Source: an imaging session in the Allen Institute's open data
# The cells that wait: a rarely used ensemble in mouse motor cortex

For a quarter of an hour, a scattered group of neurons in this mouse's motor cortex can look almost idle. Then its members switch on together, stay on for ten to thirty seconds, and fall quiet again. While they are on, the other cells usually do less. This happened eight times in about an hour, and largely the same cells took part each time.

The experiment was built for something else: to teach the mouse to earn water by activating one chosen neuron. That neuron showed no clear learning, and kept the partners it already had at rest. What the session shows best is one patch of cortex shared among three intermingled populations. One is active as the reward approaches, one during drinking, and one during an occasional state that nobody asked for.

## The circuit and the experiment

Layer 2/3 of motor cortex combines input from sensory cortex, frontal cortex and thalamus, and drives the deeper layers that project to the brainstem and spinal cord. Its excitatory cells also excite one another and recruit local inhibitory neurons. Here they were imaged 150 µm deep in the primary motor cortex of a head-fixed, six-month-old male mouse. They carried the calcium indicator jGCaMP8s, which brightens when a cell fires. Activity is given as a percentage of a cell's usual brightness. The account rests on 261 clearly active cells of cell-body size. Inhibitory neurons were not labelled.

In the task, logged as this mouse's third session, the brightness of one "conditioned cell" set the speed of a water spout. After a tone, the cell had ten seconds to bring the spout within reach, which took about 13 steps. Steps followed the cell's activity by about 0.4 s, and followed it more closely than they did any other cell. There were 98 trials in 16 minutes, with three to four minutes of rest on either side. At the start and end of the session, a laser gave 0.09 s pulses at 50 single sites, exciting cells that carried the light-gated channel ChRmine. Detector gaps in those periods cost nearly a tenth of the recording.

Licks and spout steps are the only behavioural records available. Pupil size, posture and limb movements are unknown. Distances are scaled to the size of cell bodies; the logged scale would make them 1.6 times larger. Unless another study is named, every number comes from this one session in one mouse.

## 1. About one active cell in ten belongs to a rarely used ensemble

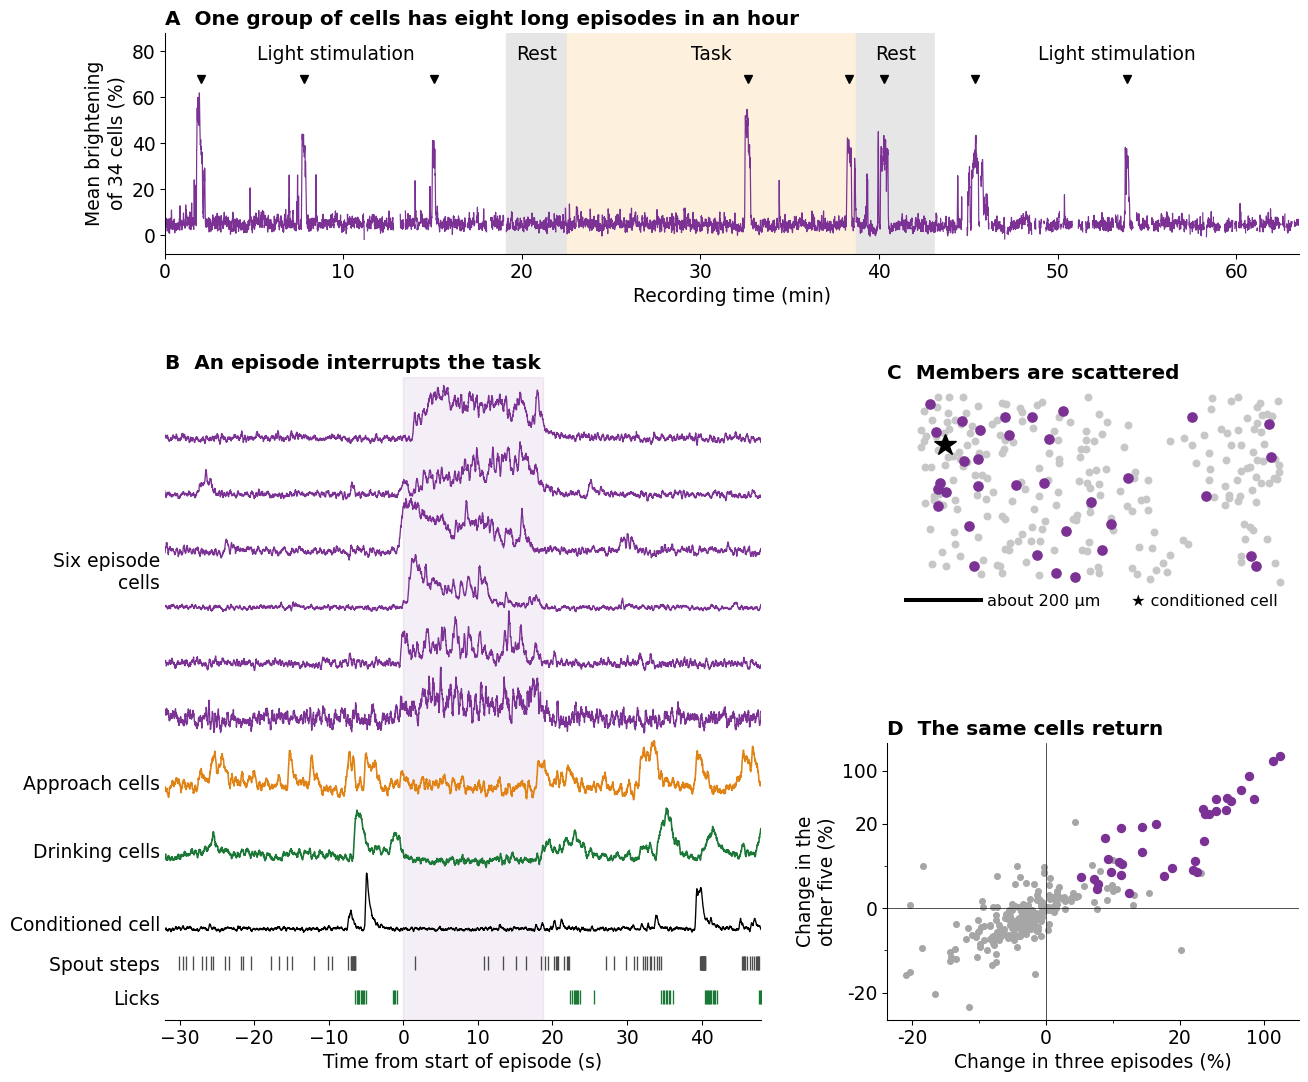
The eight long episodes (triangles in panel A) lasted 11 to 28 s, with a median of 17 s, and filled 4.4% of the usable recording. Two came during the task, one during rest and five during light stimulation, so none of these conditions was needed to produce them. A few briefer flares also occurred, often close to a long episode.

Thirty-four cells, 13% of the population, brightened reliably both in the three episodes of task and rest and, separately, in the other five. The pattern across all cells was nearly the same in those two sets (correlation 0.92, panel D). The first and last episodes were more than 50 minutes apart.

Members averaged 8.6 sharp calcium transients per minute during episodes, against 0.85 at other times in task and rest. A core of 14 cells brightened by 22 to 149%, averaged over whole episodes. For the typical core cell, 80% of its clearly active time in task and rest fell within the 6% of that period taken up by episodes and flares. A ten-minute recording could easily have classed such a cell as nearly silent.

Members spanned almost the whole field, roughly 900 µm, and were no more clustered than cells picked at random. Their close neighbours behaved like any other non-member. Within an episode each member had its own time course: some peaked early and faded, and others built up (panel B). That order repeated only weakly between episodes, and the members' fast fluctuations were essentially uncorrelated. They share a slow on-off state, with little sign of common beats or a fixed sequence.

A shift of the brain under the microscope can imitate such a state, and some shift probably did occur. Inactive structures changed by a few percent during episodes, and did so as repeatably as the weakest members. The secure members are the 8% of cells that brightened by more than 10% in both sets of episodes, which almost no inactive structure of their size did. A sustained displacement does not explain a doubling of brightness, or a tenfold rise in sharp transients. Nor did the signal leak in from the neuropil, the mesh of axons and dendrites around the cells. In mid-episode the neuropil stayed within about 3% of its usual brightness.

## 2. The cells that do the task fall quiet while the ensemble is on

During episodes in task and rest, the other cells dropped from about 1.6 to 0.8 transients per minute. The fall was about 60 and 75% in the two task episodes, making them the quietest stretches of the task. It was roughly a third during light stimulation and slight at rest, when equally quiet spells often came without an episode. The conditioned cell was less active than usual in seven of the eight.

This had a cost. During the two episodes in the task, the spout made 0.4 steps per second, against 2.1 at other times in that half of the task. Four trials overlapped these episodes. Three failed, and the fourth succeeded only after the ensemble had switched off. Episodes are not the usual cause of failure, however: 14 of the session's 17 misses occurred without a long one.

The division of labour ran both ways. Only 8 of the 34 members (24%) increased their activity at some stage of a trial, against 48% of other cells. Of the 14 core members, only one did.

What was the mouse doing? My guess is grooming, which comes in occasional bouts, occupies the forelimbs and interrupts other activities. Another sustained action or posture would fit too. One published result counsels caution. In grooming rats, motor cortex and striatum changed their firing mainly at the transitions into and out of the behaviour (Sjöbom and colleagues, 2020, Science Advances), whereas these cells stayed on throughout.

A general rise in arousal fits poorly, because most cells became quieter. The likelier mechanism is that a different action brings a different pattern of input, which selects its own cells. The others may lose their usual drive, be inhibited by the ensemble, or both.

## 3. The conditioned cell earned water without clearly learning

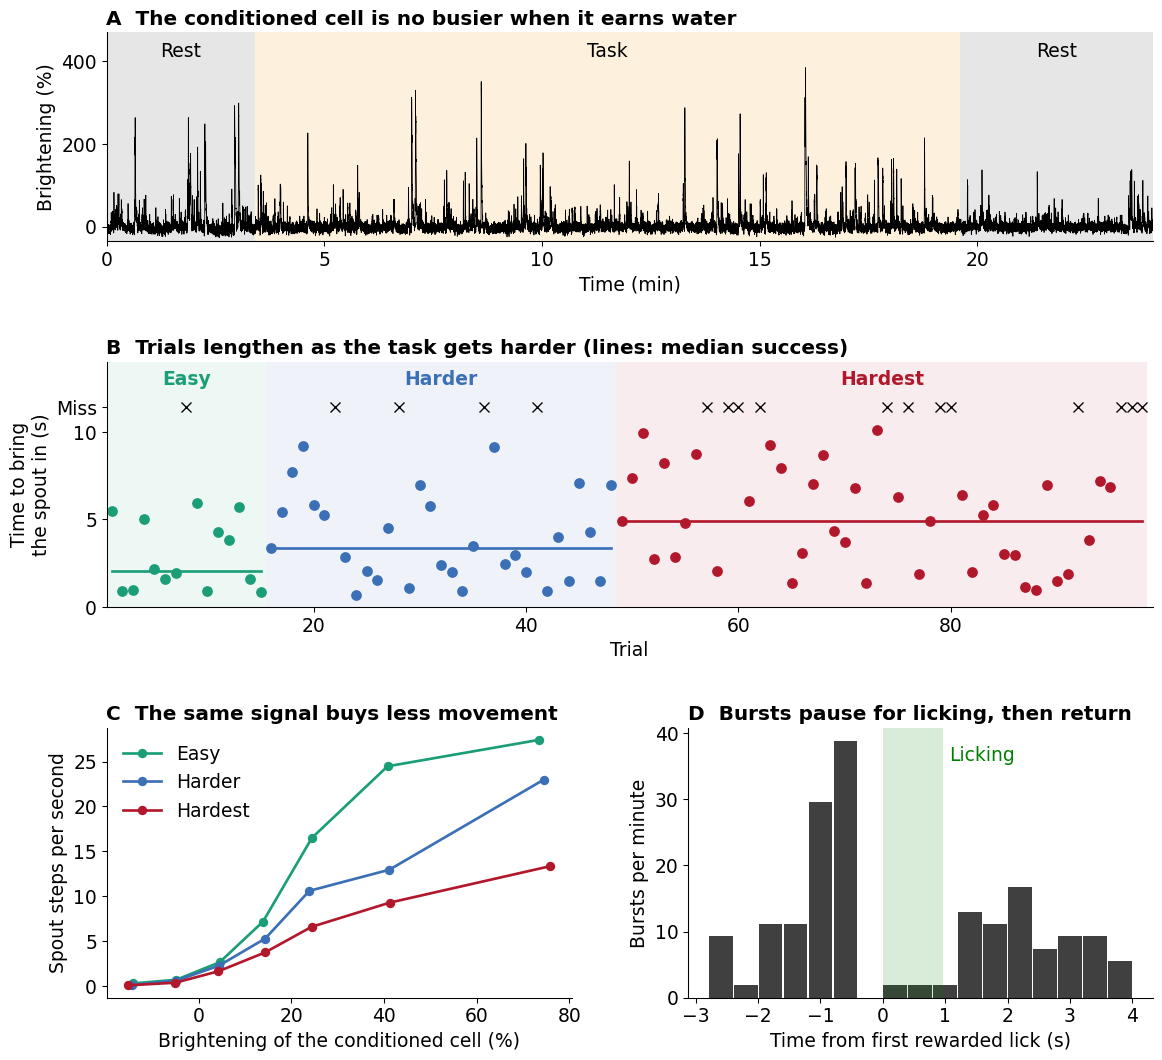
The mouse was rewarded on 81 of 98 trials, including 19 of the first 20. Successes went from 44 of 49 in the first half to 37 of 49 in the second, and the median successful trial lengthened from 3.2 to 4.9 s.

The slowdown need not mean that the mouse tired, because the task became harder (panels B and C). The same 40% brightening moved the spout about 25 steps per second at first, 13 from about trial 16, and 9 from about trial 49. The cell's baseline dimmed by only about 3%, far too little to explain this. The spout's sensitivity was presumably turned down twice, although no change is logged.

The cell did not answer with more activity. It produced 9.7 bursts per minute in the rest before the task, 6.4 during the task and 4.3 afterwards. A burst here is a brightening of more than 50%. The rate was nearly the same in the two halves of the task, 6.6 and 6.3 per minute. By comparison, across 78 sessions of this kind of task, conditioned cells increased their activity 2.2-fold on average within 40 trials (Daie and colleagues, 2026, bioRxiv preprint).

All 52 trials containing a burst succeeded. But 29 rewards came without any, because small fluctuations also moved the spout: 46% of all steps were made while the cell was within 20% of its baseline. Between the two halves this creep slowed from 1.8 to 0.9 steps per second, and rewards won without a burst fell from 23 to 6. Meanwhile trials containing a burst rose from 21 to 31, which hints at adaptation. But later trials were longer, and the rise in burst rate within trials, from 5.6 to 7.0 per minute, was well within chance.

Had it been driving the spout, the cell's earlier resting activity would have won about 98% of trials at the easiest setting. At the hardest it would have won 74%, close to the 76% that the mouse achieved. Its quieter, dimmer final rest would have won 28% at that setting. The cell could largely meet the demand before the task began, which probably left little pressure to change.

## 4. Activity passes from approach cells to drinking cells

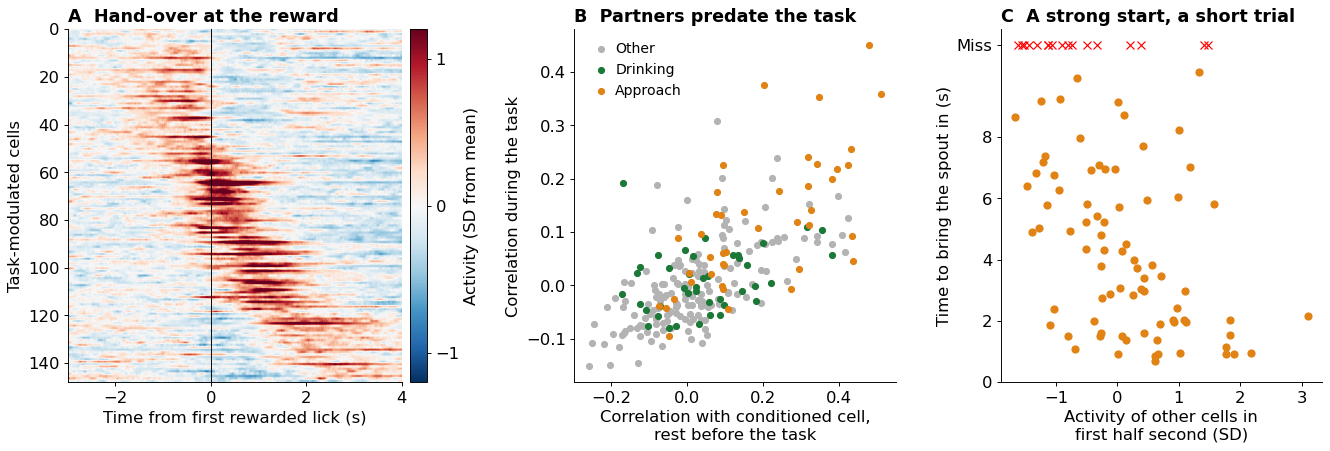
Although only one cell controlled the spout, 118 cells (45%) increased their activity at some stage of a trial. Thirty-two rose at the start, 62 in the second or so before reward, and 66 during drinking, with some cells counted more than once. The first two counts are hard to separate from a simultaneous rise in the neuropil. The weakest responses are also uncertain, since about a tenth of inactive structures brightened at each stage, by about a third as much.

The changeover takes about a second and is centred on the first lick, with cells peaking one after another. Panel A shows it on trials other than those used to order the cells. Leaving aside the conditioned cell and the episode ensemble, 48 cells were active at the start or during the approach but not during drinking. I call these approach cells. Another 43 were active during drinking but not at those earlier stages. A quarter of the population dimmed slightly during drinking, but inactive structures did so about as often, so this need not be inhibition.

The drinking cells responded only about a fifth as strongly to 17 unrewarded lick bouts. Those bouts were short, one to five licks, so the cells could be signalling either water or sustained licking and swallowing.

The conditioned cell behaved like an approach cell. It burst only three times in the 1.2 s after the first lick, across all 81 rewards, where about ten bursts would be expected. Then it resumed (panel D of the previous figure). Of its 104 bursts during the task, 42 came between drinking and the next trial, when they could earn nothing. Because a new trial waited for the cell to be quiet, such bursts lengthened the median pause from 4.1 to 6.1 s.

Daie and colleagues saw activity after the reward in mice that did learn, so it is no sign of failure. It would fit a cell tied to some movement that stops for drinking and resumes afterwards. That movement is a guess, since none was observed.

## 5. The conditioned cell's partners were in place before the task

Cells that fluctuated with the conditioned cell during the first rest also did so during the task. Across 246 cells, excluding its immediate neighbours, the two sets of couplings correlated at 0.67 (panel B). The pattern of co-activity at rest was enough to predict the conditioned cell's moment-to-moment task activity from the other cells, with a correlation of 0.45. Traces shifted in time stayed below about 0.10. Part of the coupling is a fluctuation shared by the whole field. Discounting it weakened the match between rest and task to 0.43, but barely changed the prediction (0.41).

The two task populations differed in how much they owed to the first rest. Approach cells were as correlated with one another then as in the task, averaging 0.09 in both, largely through that field-wide fluctuation. They loosened to 0.04 in the quieter final rest. Drinking cells were only weakly linked at rest (0.04), came together in the task (0.12), and separated again afterwards (0.04). The approach group thus seems to be part of the cortex's spontaneous repertoire, while the drinking group is probably assembled by an input that arrives with the reward.

The task left no evident imprint on resting activity. The pattern of correlations among all cells resembled the task pattern no more after it (0.32) than before it (0.36). The conditioned cell's own couplings matched the task less well in the final rest (0.34), when it was least active.

The simplest reading is that the spout was connected to one member of an existing group, perhaps a group engaged by spontaneous movements. Shared input could hold such a group together without strong connections between its cells.

## 6. The first half second foretells the trial

Some trials began with a strong rise in the population and others with hardly any. Activity in 30 start-responsive cells, chosen on separate trials and not including the conditioned cell, predicted how long the trial would take (rank correlation −0.49, panel C). After the strongest third of starts, the spout arrived in a median of 2.0 s, and 30 of 32 trials succeeded. After the weakest third it took 7.7 s, and 21 of 32 succeeded.

Most of this is the conditioned cell firing with its partners. Its own brightness in that half second, which is what moved the spout, predicted the trial better still (−0.64). Allowing for it and for time in the session left the group with little to add (−0.13). A fast trial therefore begins with a rise shared by many cells, although only one of them counts.

Readiness to act probably varies between trials and sets how strongly the group is engaged. Arousal, movement and early sensation from the spout cannot be separated here. The rise also began a few tenths of a second before the logged tone. It may respond to the spout resetting, or the clocks may be offset, so it cannot be called either auditory or anticipatory.

## 7. Exciting a few cells suppresses their surroundings and ignites nothing

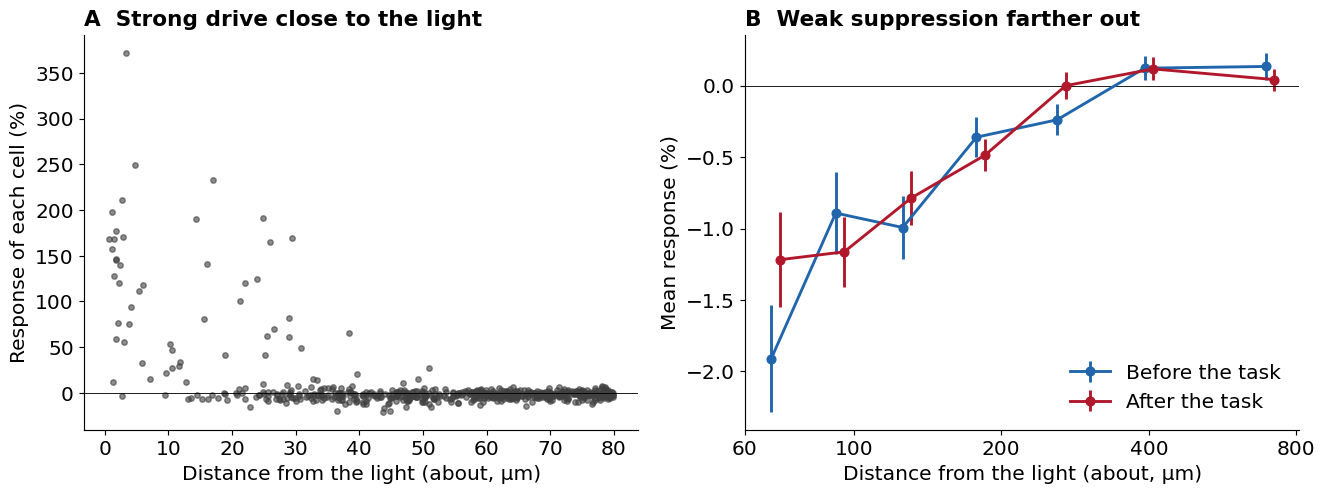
Light pulses drove 25 of the 27 cells within about 10 µm of a target, with a mean brightening of 119% across the 27. They also drove 28% of cells 20 to 30 µm away, so a pulse often excited more than one neuron.

Farther out, the effect reversed. Cells about 60 to 220 µm away dimmed by 0.8% on average, relative to their response to distant pulses. The dip was small but consistent, appearing around 47 of the 50 sites, and had mostly faded within a second. It was larger, 1.5%, with no neuropil correction, so the correction did not create it.

A narrow excited centre with a broad suppressed surround is known from auditory and parietal cortex (Khoury, Ferrone and Runyan, 2025, Journal of Neuroscience). The usual explanation is that excitatory cells recruit inhibitory neurons with many local targets. That is probable here too, although sites with stronger direct responses did not produce reliably deeper suppression.

Specific excitation was scarce. Of 12,408 pairings of a site with a cell beyond 60 µm, 25 showed clear excitation, against about 8 expected by chance. Stray light could account for some of these. Cells that were active together in the task were no more likely to excite each other. Daie and colleagues did find a weak relation of that kind within 100 µm, stimulating ten cells at a time across many sessions.

Three members of the episode ensemble happened to lie within reach of the light, and brightened by 80 to 150%. The pulses that reached them, about 40 per site, neither recruited the other members nor started an episode. These members, briefly driven one or two at a time, are not triggers. That is consistent with an outside input as the source of episodes, but leaves open whether many members firing together could sustain one.

The surround was equally deep before and after the task, 0.8% both times. Its late tail was somewhat stronger afterwards, an isolated result that needs repeating. Changes in individual pairings were no larger than noise. Only large changes could have been detected, and the conditioned cell was never a target.

## What this patch of cortex appears to do

In this mouse, superficial motor cortex switched among largely distinct, intermingled sets of cells as the animal's situation changed. The conditioned cell earned its rewards as a member of one set that was already there at rest. Brief local excitation produced mainly suppression, which could help one set exclude another, though that role is a guess. The rarest set shows that a nearly silent neuron may be strongly and reliably engaged by something that happens only a few times an hour.

